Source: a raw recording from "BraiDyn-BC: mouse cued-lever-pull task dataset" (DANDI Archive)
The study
The dataset links cortex-wide calcium imaging to behaviour in 25 mice trained over 15 sessions to pull a lever after a tone for water. The same mice were also imaged at rest and, after training, under anaesthesia during sensory stimulation.

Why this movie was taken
It is one of many recordings, an excerpt from a sensory session not chosen for what it shows. Head-fixed male mouse, 124 days old, VGluT1-Cre::Ai162, with GCaMP6s in excitatory neurons; wide-field imaging through intact skull gives population activity, not single cells. Olfactory bulbs at top, visual cortex at bottom, left hemisphere on the left. Left panel: blue-excited fluorescence, fixed contrast. Right panel: blue minus violet dF/F, reducing blood-flow signals (some remain on vessels), relative to each pixel's 25th percentile in the clip; black -6.3%, white +22.4%. Clip 0 to 59.4 s, 199 frames about 0.3 s apart, each averaging 9 raw frames, so fast changes are blurred. Motion-corrected by the authors; no bleaching correction. Spatial scale not recorded; no behavioural video. Stimuli: right whisker pad 3.9-4.9, 33.0-34.0, 58.3-59.3 s; flashing light to left eye 14.2-15.2, 42.2-43.2 s; white noise 22.5-23.5, 50.2-51.2 s.

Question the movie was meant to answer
Does activity across the dorsal cortex change with each kind of stimulus, and if so where and when, compared with activity at other times?

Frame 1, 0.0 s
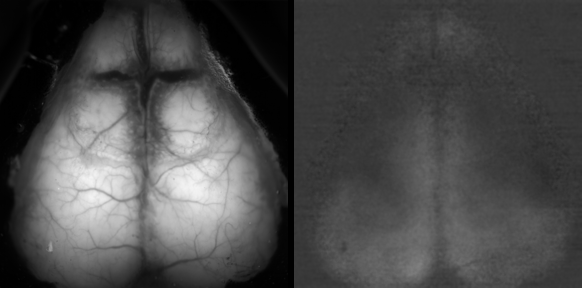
The dorsal cortex of an anaesthetised mouse is seen here through intact skull, from the olfactory bulbs through motor and somatosensory areas to retrosplenial cortex along the midline and visual cortex at the back. Excitatory neurons carry GCaMP6s, which brightens when spiking and synaptic drive let calcium in, so each pixel pools many cells, their dendrites and axons. The indicator decays over about a second, and vessels and the midline sinus absorb light, leaving dark branches in the raw fluorescence.

Sensory input normally reaches cortex through thalamus and mostly crosses over. The right whisker pad should therefore engage left barrel cortex, the left-eye flash should engage right visual cortex, and noise should engage auditory cortex, which lies at the far lateral edge of this view. The experiment asks whether such responses stand out from spontaneous activity, which under anaesthesia often comes as slow, widespread waves.

No stimulus has yet been given, and the cortex is not uniformly quiet. Medial cortex beside the midline and posterior cortex in both hemispheres sit a few percent above their low reference, while frontal-lateral and central somatosensory regions stay near it. This roughly symmetric pattern is ongoing activity, probably part of a slow fluctuation, although residual blood-flow signal could contribute.

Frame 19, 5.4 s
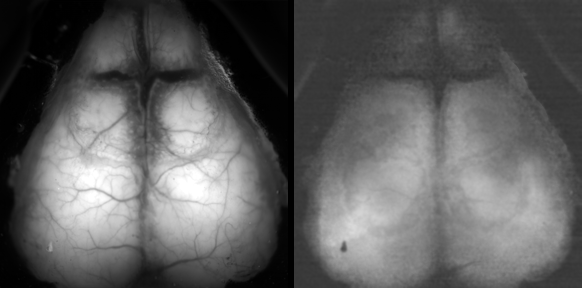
The cortex passes through two spontaneous waves and then starts a third, led by left barrel cortex, just after right whisker stimulation begins. Before any stimulus, activity rises across both hemispheres near 0.6-0.9 s, falls until medial cortex sits below its reference at 1.8-2.1 s, with faint lateral bands and paired spots left in visual cortex, and rises again near 3.3 s. This mirrored waxing and waning fits slow waves, in which excitatory populations become active and then fall silent together, probably coordinated by callosal and thalamic links.

Stimulation starts at 3.9 s as the second wave is dying. By 4.2 s GCaMP6s is already climbing in left posterolateral cortex, at the expected site of barrel cortex, while its right counterpart is still falling; by 4.5 s the two differ by over 5%. This early, one-sided start fits crossed whisker input through thalamus. A compact right parietal-somatosensory patch, probably hindlimb or trunk cortex, also lights up, so the left is not alone. By 5.4 s activity covers most of both hemispheres and the sides have drawn closer, as if the input triggered or joined a spreading wave. One trial cannot exclude coincidence.

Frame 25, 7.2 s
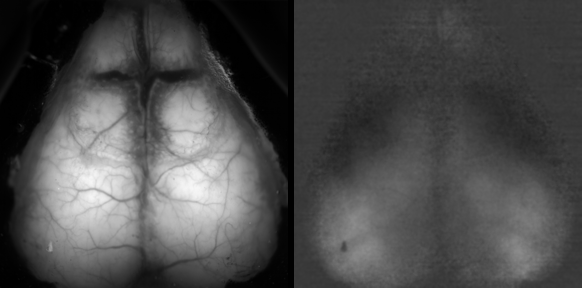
The cortex carries one large active state to its peak and then shuts it down almost everywhere. As frontal-lateral cortex loses activity, excitatory populations in posterior cortex and along the midline keep gaining it, so the active zone shifts backward in both hemispheres. GCaMP6s peaks at 6.0-6.3 s, strongest in left posterolateral cortex, although the right has nearly caught up.

A peak over a second after whisker stimulation ended is late for direct thalamic drive, even with a slow indicator. The mirrored spread fits a slow wave, perhaps recruited by the stimulus; the sign of crossed input is the left barrel lead at the wave's start, not the side balance at its peak.

Most of the signal disappears between 6.3 and 7.2 s, about as fast as GCaMP6s can decay, suggesting neurons fell silent together, probably in a down state. Paired posterolateral patches fade last, while frontal-lateral cortex drops below its reference, through silence or perhaps incompletely corrected blood flow.

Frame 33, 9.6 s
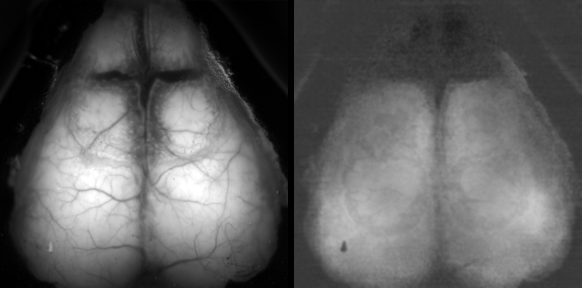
The cortex finishes shutting down, then launches another widespread active state with no stimulus to prompt it. The posterolateral patches fade until nearly all dorsal cortex reaches a low at 8.1 s, supporting a shared down state. GCaMP6s returns first in strips beside the midline (8.4 s), especially on the left, with faint posterior activity. It then rises across both hemispheres by 8.7 s and strengthens through 9.6 s, probably as recurrent and callosal excitation recruits neighbouring populations.

The right posterolateral cortex, near barrel and higher visual areas, now becomes slightly the brightest patch. Spontaneous waves can therefore favour one hemisphere, so a bias in a developed wave is not by itself a sign of crossed input. This wave's two sides rise together, however, unlike the left-only start during whisker stimulation.

The olfactory bulbs do not join the rise and fall below reference, so the wave appears largely cortical; blood flow could contribute to their drop. Scattered light may exaggerate the cortical wave's uniformity, since tissue edges outside the brain brighten too.

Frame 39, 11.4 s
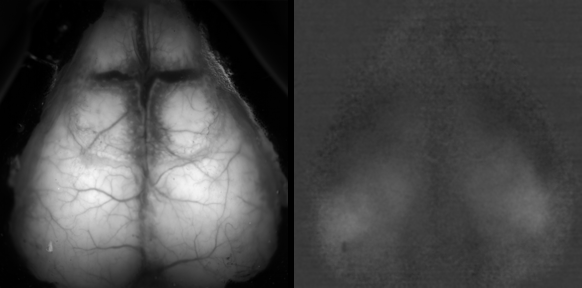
The cortex completes a second large active state and shuts it down with no stimulus near. GCaMP6s rises to a peak around 10.2 s, strongest in right posterolateral cortex with a slightly weaker partner on the left, while frontal-lateral cortex has already levelled off. Posteromedial cortex, probably retrosplenial and medial visual areas, then fades ahead of its lateral neighbours. By 11.4 s only paired posterolateral patches, with faint extensions into parietal-somatosensory cortex, remain clearly active.

The wave after whisker stimulation also faded frontal-lateral first and posterolateral last. Its repetition about 4 s later suggests that intrinsic cortical and thalamic circuits shape the sequence, and that whisker input mainly affected how the first wave began: its early lead in left barrel cortex, and perhaps its timing. Posterolateral populations probably stay depolarised longer, although their higher peak alone would keep them visible longer as the indicator decays. Most signal disappears within 1.2 s, fitting another shared down state, probably brought on by adaptation and inhibition.

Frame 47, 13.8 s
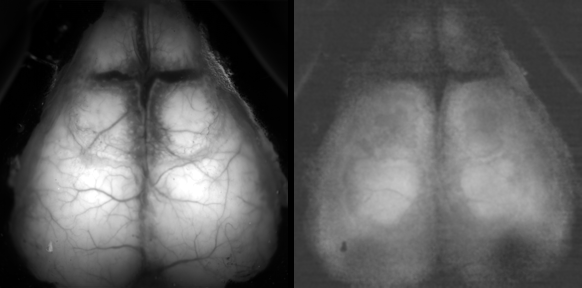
The cortex leaves its down state and starts a third large active state, again without a stimulus, but this one takes a different course. After the low at 11.7-12.0 s, GCaMP6s returns beside the midline and in posterior cortex, then spreads forward by 12.6 s, with right posterolateral cortex strongest. By 13.5 s activity concentrates in paired, sharply bordered central patches, probably limb and trunk somatosensory cortex with adjoining parietal areas, while retrosplenial and visual cortex dim; the posteromedial part partly recovers by 13.8 s. The sharp borders suggest that single areas, perhaps with their own thalamic partners, can dominate a wave.

My earlier suggestion of a fixed sequence ending posterolaterally was too strong. The olfactory bulbs now brighten too, late and slightly more on the right.

A patch in right visual cortex stays near or below reference from 12.3 s, with a fainter left counterpart. Locally silent neurons or residual blood signal could explain it, and it sets an uneven baseline for the coming left-eye flash.

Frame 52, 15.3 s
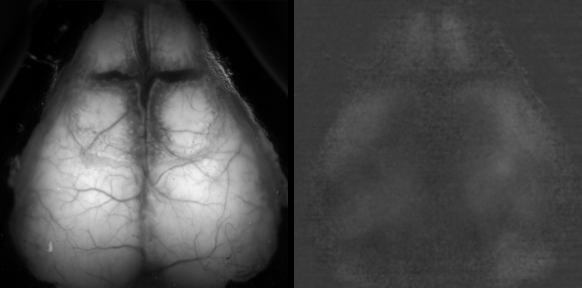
This large active state shuts down during the left-eye flash, while right visual cortex moves against the trend. GCaMP6s peaks at 14.1 s, about when the flash begins, so the wave was already under way. Frontal-lateral cortex dims first, then the midline strips and central-posterolateral patches fade by 15.3 s. This third large wave with early frontal-lateral shutdown supports a recurring order, despite its different build-up. The olfactory bulbs stay faintly active, so their rhythm is partly separate from the cortex's.

The low patch in right visual cortex fills in by 14.7 s, then stands slightly above its surroundings at 15.0-15.3 s, with only a weak left posterior counterpart. Right visual cortex goes from nearly 4% below its left partner to about 2% above it within a second. Timing and side fit crossed visual input through thalamus, making this a candidate evoked response, though the rise itself is only about 2%. Spontaneous recovery of a previously silent area remains possible, and much of the change in balance comes from the left side fading. Frontal-lateral cortex also brightens bilaterally by 15.3 s, perhaps starting another wave.

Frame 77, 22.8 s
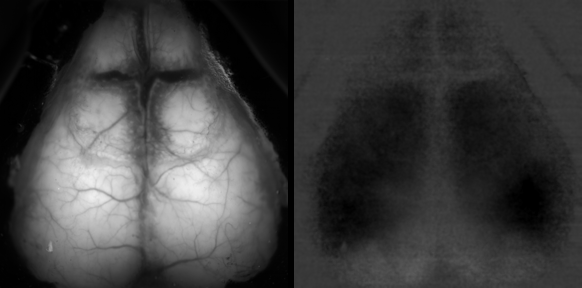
The cortex runs a frontally dominated wave, then a near-uniform one, and falls into its deepest low yet. By 16.5-16.8 s excitatory populations in frontal-lateral cortex (probably motor and anterior somatosensory) reach their highest level so far, about 11-13%, with paired visual areas active too while posterolateral and central cortex stays low. At 17.7 s frontal-lateral cortex still holds signal after medial and posterolateral cortex has dropped below reference, so the frontal-first, posterolateral-last shutdown I described is not fixed.

GCaMP6s is high across both hemispheres at 19.2-19.5 s, then near reference by 20.4 s except in visual cortex, strongest on the right, and the olfactory bulbs. Right visual activity outlasting the flash by over 5 s, with a left partner, weakens my reading of it as a simple evoked response.

The low is deepest at 21.9-22.2 s and suggests widespread silence, perhaps deepened by uncorrected blood flow. Visual and posteromedial cortex begin to recover by 22.2 s, before the noise starts, and lead clearly by 22.8 s. This wave therefore began on its own, and lateral cortex, nearest auditory areas, shows no early response.

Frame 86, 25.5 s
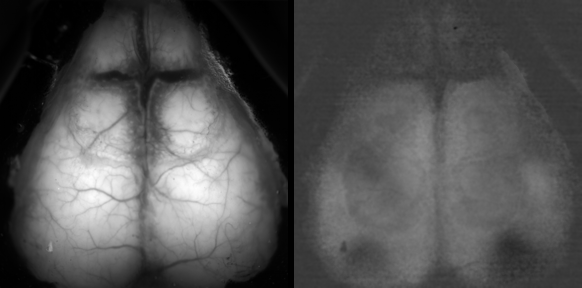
The cortex runs through a brief active state, falls silent, and begins another, with peaks only about 2 s apart rather than the 2.7-3.9 s seen earlier. GCaMP6s rises across both hemispheres by 23.4 s, late in the noise. By 24.0 s activity survives mainly in paired frontal-lateral bands, probably motor and anterior somatosensory cortex, which fade by 24.6 s. Like the wave at 17.7 s, this one ends frontally, so the site of last activity varies between waves.

Far-lateral cortex, near auditory areas, stands slightly above adjoining cortex on the left at 23.4 s, a possible noise response, but it rises in step with the wave. Lateral patches return at 25.2 s, brightest on the right, about 1.7 s after the noise ended. That is late for direct thalamic drive and probably belongs to the new wave, though the noise could have influenced its timing.

As this wave strengthens, beginning beside the midline and laterally, paired spots in visual cortex lag, probably because local populations there join late or remain silent.

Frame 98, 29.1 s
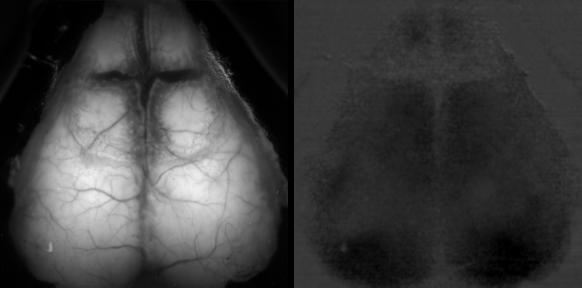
The cortex cycles from one active state through a down state into another, then falls silent again, with no stimulus present. The 25.5 s wave has largely faded by 26.1 s and is gone by 26.7 s. GCaMP6s is back across both hemispheres by 27.3 s and strongest at 27.6 s, so peaks still come about 2 s apart. This wave concentrates in paired, sharply bordered central-to-posterolateral patches, much like those at 13.5 s, supporting recurrent recruitment of the same areas, probably somatosensory and parietal. Those patches are among the first to recover (27.0 s) and fade last, leaving a deep, widespread low at 29.1 s.

The paired visual spots, especially the right, never catch up with their surroundings, so "late joining" no longer explains them. They rise only modestly and form the darkest part of each low, suggesting weak local recruitment, perhaps with residual blood signal. Visual cortex therefore shifts its participation without a flash, further weakening the earlier flash response.

The olfactory bulbs brighten at 25.8-26.1 s as cortex fades, again keeping a partly separate rhythm.

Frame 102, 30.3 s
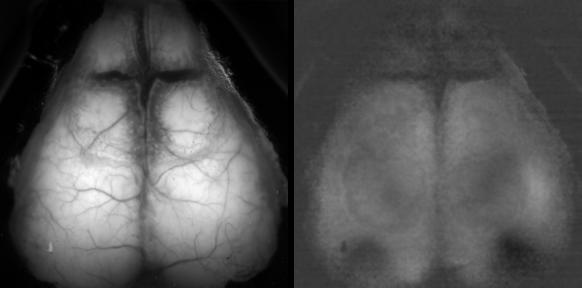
The cortex ends its down state and launches another widespread active state with no stimulus present. The low deepens slightly to 29.4 s; then posteromedial cortex and a faint right lateral focus begin to recover at 29.7 s. By 30.0 s GCaMP6s has risen beside the midline and through frontal cortex in both hemispheres, and it strengthens further by 30.3 s.

The central somatosensory-parietal patches, which dominated the last wave and faded last, now lag behind their surroundings. Their neurons may still be adapted, for example through activity-dependent potassium currents or depressed synapses. Adaptation cannot be the whole answer, because the same patches also lagged at 24.9-25.2 s after a wave they had not dominated. Nor can it easily explain the paired visual spots, which joined the last wave weakly yet remain lowest, especially on the right.

The brightest site is right lateral cortex, level with the central patches and so probably face or secondary somatosensory cortex rather than auditory cortex, with a weaker left partner. A similar right-biased patch followed the noise at 25.2 s, so its return without sound further weakens a noise-evoked reading.

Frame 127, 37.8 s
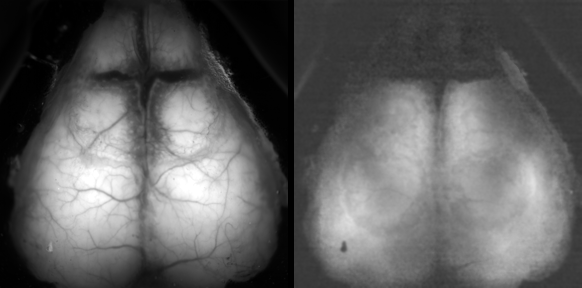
The cortex passes through several active states, and in the one that begins during right whisker stimulation left barrel cortex leads. The first is strong by 31.5 s, brightest in right posterolateral cortex, and fades to paired posterolateral patches by 32.7 s. The visual spots fill in during that peak, so my claim that they never catch up was too strong; their recruitment varies and can come late.

Stimulation starts at 33.0 s, near the low. By 33.3 s a compact left posterolateral patch, at the same barrel-cortex site as in the first trial, is climbing while its right counterpart still falls and frontal cortex is at its lowest. At 33.6-34.2 s GCaMP6s rises across both hemispheres, yet the left site stays 5-7% above the right and is the strongest anywhere. The left patch was only about 1% stronger beforehand, so most of the difference arises within 0.6 s of onset, as before. That repeat makes crossed thalamic input the best explanation, with the broader wave joined or triggered.

By 35.4 s medial and central cortex is deeply low, probably a down state, while right visual cortex and the olfactory bulbs stay relatively active without a flash. Frontal-lateral populations recover first (35.7-36.6 s), then midline and posterolateral cortex dominate by 37.8 s, showing that wave onset also varies.

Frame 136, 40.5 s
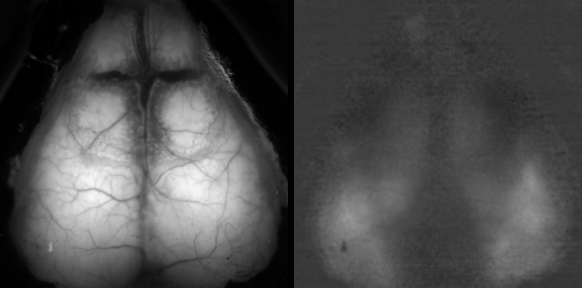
The cortex sustains one active state through two surges, with no stimulus present, and then shuts down. GCaMP6s first peaks around 38.4 s beside the frontal midline and in both posterolateral cortices. Retrosplenial and adjoining medial visual cortex then dim into a bordered low zone by 39.0 s, while posterolateral populations stay active. By 39.6 s the signal rises again on both sides, strongest in right posterolateral cortex, and the medial zone partly refills. Populations that never fell silent probably re-excited their neighbours through recurrent and callosal links, though renewed thalamic drive could do the same. This makes the wave longer and less all-or-none than most earlier ones.

Most activity drops between 39.6 and 40.5 s, leaving paired posterolateral patches last and frontal-lateral cortex slightly below reference. The olfactory bulbs rise faintly with this wave, so their separation from the cortical rhythm varies. Lateral visual cortex is still raised on both sides before the next left-eye flash, complicating its baseline.

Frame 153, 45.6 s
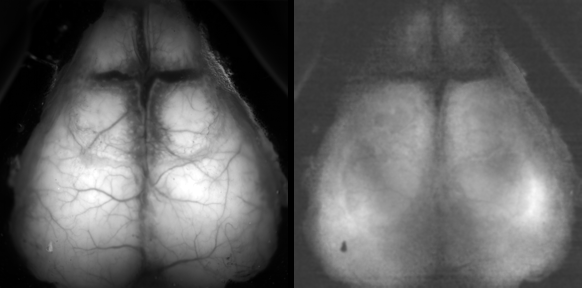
Visual cortex, mainly on the right, becomes active during the left-eye flash while the rest of the cortex quiets. An unprompted wave peaks at 42.0 s and is still widespread at 42.3 s, just after flash onset, with paired parietal-somatosensory patches and right lateral cortex active but medial visual cortex low. From 42.3 to 42.9 s right visual cortex doubles from about 5 to 10%, ahead of the left, as frontal, central and barrel cortex fall. This rise against the trend on the crossed side repeats the first trial and fits thalamic visual drive.

The evidence is still weak. The left visual area follows within 0.3 s, and the right's excess over it (2-3%) is barely larger than at 41.4 s, before the flash. Right visual cortex stands out again in the next lull, at 44.4-44.7 s, after a broad wave at 43.5-43.8 s. Visual populations may be favoured in lulls between waves, with the flash adding to that phase.

By 45.6 s another wave is strong, brightest in right lateral somatosensory rather than visual cortex, so probably not a direct flash response. Both olfactory bulbs brighten as well.

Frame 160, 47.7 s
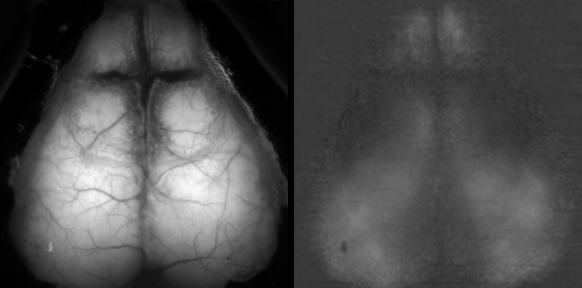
The cortex carries this wave backward and then shuts it down, with no stimulus present. Excitatory populations in right posterolateral cortex drive GCaMP6s to the top of the displayed range by 46.2 s, well above their left partner, while frontal-lateral cortex is already dimming. By 46.8 s that focus has eased, but visual areas on both sides have strengthened and the low retrosplenial zone has partly filled. Activity probably passes from the focus to neighbouring areas through corticocortical links, with adaptation curbing the first populations recruited; shared thalamic drive could produce a similar sequence.

Visual cortex thus becomes active over 3 s after the flash ended, and on both sides, again showing it needs no flash to do so. Most signal drops from 46.8 to 47.4 s. Frontal-lateral cortex falls to or below reference and partly recovers by 47.7 s, leaving faint posterolateral and visual patches: the frontal-first order returns, as a tendency rather than a rule. The olfactory bulbs hold a steady 2-4% while cortex fades, so they stand out by persisting rather than by brightening.

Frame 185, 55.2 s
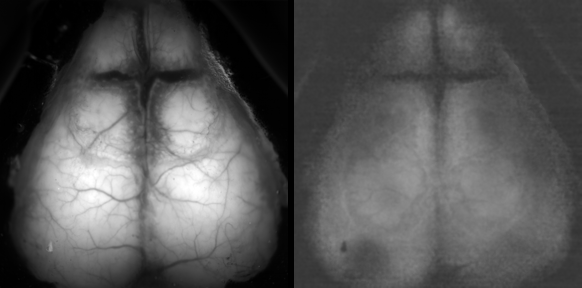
The cortex runs through four unequal active states separated by silence, and one of them peaks during the noise. A moderate wave peaks at 48.3 s and is gone by 49.5 s. Visual and midline populations then rise at 50.1 s, about when the noise begins, while lateral somatosensory cortex stays low. By 50.7 s activity is widespread, and right posterolateral cortex, near barrel and higher visual areas, reaches about 11% against 4% on the left, the sharpest swing to one side so far. The noise may have boosted it. However, the posterior start fits a wave already forming, the focus lies medial to where auditory cortex should be, and the first noise gave nothing similar.

Most cortex is at or below reference by 51.9-52.5 s. Left lateral cortex is lowest, having barely joined the wave, while right visual cortex becomes active without a flash. The next wave peaks at 53.4 s and ends in frontal-lateral bands; after a brief low at 54.3 s a new one is high nearly everywhere by 55.2 s, strongest medially and centrally.

The low visual spot is now clearest on the left, correcting my view that it mainly affects the right; this favours changing local recruitment over a fixed vessel effect.

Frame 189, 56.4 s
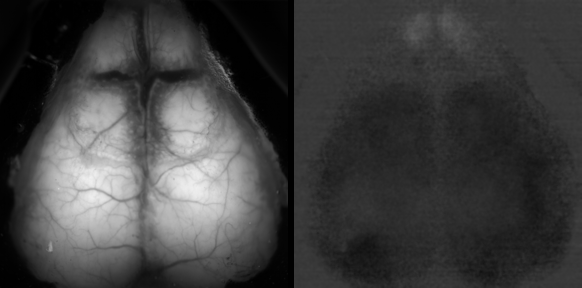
The cortex shuts its active state down almost everywhere, with no stimulus present, and enters a deep, widespread low. Frontal-lateral and right lateral populations lose activity first (55.5 s), while GCaMP6s remains high along the midline and in central-to-posterolateral cortex on both sides. Those paired territories fade last, faintly visible at 56.1 s and gone by 56.4 s. The frontal-first tendency therefore returns, probably because adaptation and inhibition end firing earlier there, or because posterolateral populations reached a higher peak and take longer to decay from view.

Most signal is lost within about 0.9 s, fitting a shared down state. Frontal-lateral and right lateral cortex end well below reference, perhaps deepened by residual blood-flow signal. The left visual spot falls too and stays among the lowest sites, with a weaker right partner, so it probably joined this wave only weakly; light scattered from active neighbours could account for part of its drop.

The olfactory bulbs stay raised after cortex falls silent, again showing a partly separate rhythm.

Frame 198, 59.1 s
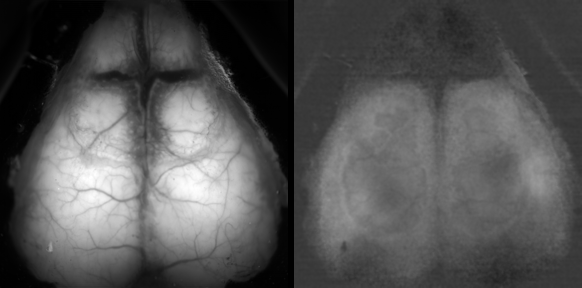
The cortex sinks into a prolonged down state, then rebounds into another widespread active state as the right whiskers are stimulated, with left barrel cortex again ahead of its right counterpart. GCaMP6s keeps falling after 56.4 s, to the bottom of the displayed range at 57.6-57.9 s, reflecting sustained silence plus indicator decay, perhaps deepened by residual blood signal. No recovery is evident until the 58.2 s frame, which spans stimulus onset; frontal-lateral and posteromedial populations then rise on both sides. The stimulus could have triggered the wave or met one just starting.

At the barrel site used in both earlier trials, the left rises faster from the outset, reaching 9% by 59.1 s against 4% on the right. The brighter right lateral focus does not contradict this: it lies farther forward, probably in face or secondary somatosensory cortex, and has led unprompted waves. The left barrel advantage has now followed all three whisker stimuli, which favours crossed thalamic input. Central somatosensory-parietal patches lag again, although they did not strongly dominate the previous wave, so adaptation alone is a poor explanation.

Visual spots remain low on both sides, while the right olfactory bulb falls below reference as cortex activates.

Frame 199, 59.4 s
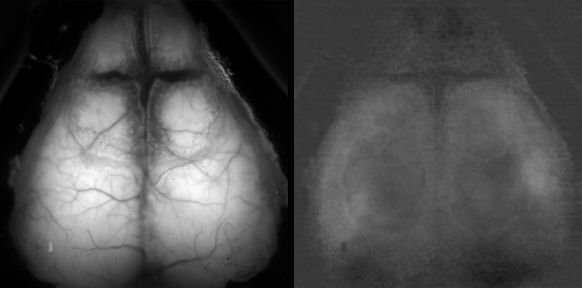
The cortex already loses much of this modest active state as whisker stimulation ends, while lateral populations hold on better. GCaMP6s beside the midline and in central cortex falls by about 40% within 0.3 s, suggesting that recruitment there was brief and weak, perhaps because neurons were still recovering from the long down state. The right lateral focus and the small left barrel patch each lose only about a quarter. The right focus stays strongest, but the left patch remains 5% above its mirror site, so the one-sided signal outlasts the wider wave. That fits crossed thalamic input, although lateral cortex has outlasted medial cortex without stimulation too. The clip ends just after the stimulus, so any later response, like the first trial's peak, would be missed.

Overall, spontaneous bilateral waves dominate. Left barrel cortex nevertheless gains on the right within about half a second of all three whisker onsets, the one convincing response here. Right visual rises during flashes are suggestive, and noise gives no consistent response.

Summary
The anaesthetised cortex repeatedly switches between widespread activity and near silence, and most of these waves arise without a stimulus. GCaMP6s in excitatory neurons rises across both hemispheres, probably through recurrent, callosal and thalamic excitation, then falls within about a second, as adaptation and inhibition probably bring on a down state. Over twenty peaks come 1.2-4.5 s apart, typically 2.7 s; the largest are near 6, 10, 38-40 and 46 s. Waves differ in build-up, favoured hemisphere and site of last activity. Frontal-lateral cortex often fades first and posterolateral cortex last (6-7, 10-11 and 47 s), but some waves end frontally (17.7, 24.0, 54.0 s). The deepest lows come at 21.9-22.2 and 57.6-57.9 s. Residual blood signal may deepen some of them.

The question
Yes for whiskers, weakly for light, not shown for noise. Within about half a second of every right whisker onset, the same left barrel-cortex site gains 3-4% over its mirror site (4.2, 33.3, 58.2 s), more consistently than expected from random timing (p about 0.03, allowing for all sites). The same gain, 1-4%, followed all six whisker trials in three comparison recordings, one from this mouse. Single swings this large also occur unprompted, so the repetition carries the case. A bilateral wave also starts climbing around each whisker onset, perhaps triggered. Right visual cortex rises against the trend during both flashes (14.7, 42.9 s), but its excess over the left was new only in the first, and it is active without flashes. A right posterolateral surge during the second noise (50.7 s) had no counterpart in the first. Unprompted waves are as large as any response. Other work finds sensory responses variable during slow-wave states, depending on time since the last wave [PMC9722264].

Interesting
1. Visual cortex often stays low while other areas activate (13.8 s, right; 29.1 s, both), yet the right is active at 20.4 and 52.8 s when most cortex is quieter. Its populations may follow a partly independent up-down cycle. Moderately sure, since the favoured side changes, though blood signal could contribute. Test with paired visual and somatosensory electrodes, plus the violet channel.

2. Central somatosensory-parietal patches dominate the 27.6 s wave, then lag at 30.0-30.3 s. Adaptation looked likely, but across the clip a patch's dominance in one wave does not predict its lag in the next. Where a wave starts may instead decide who lags. The lag is visible; its cause is a guess. Test with longer recordings and intracellular recording of excitability.

3. The olfactory bulbs follow cortex only loosely, tending to peak 0.3-0.6 s later, and sometimes fall as it rises (9-10 s). Bulb potentials follow nasal airflow in awake mice [PMC4877487], so changes in breathing could contribute. Sure of the weak coupling, unsure of its source. Test with faster imaging, respiration recording and nostril occlusion.

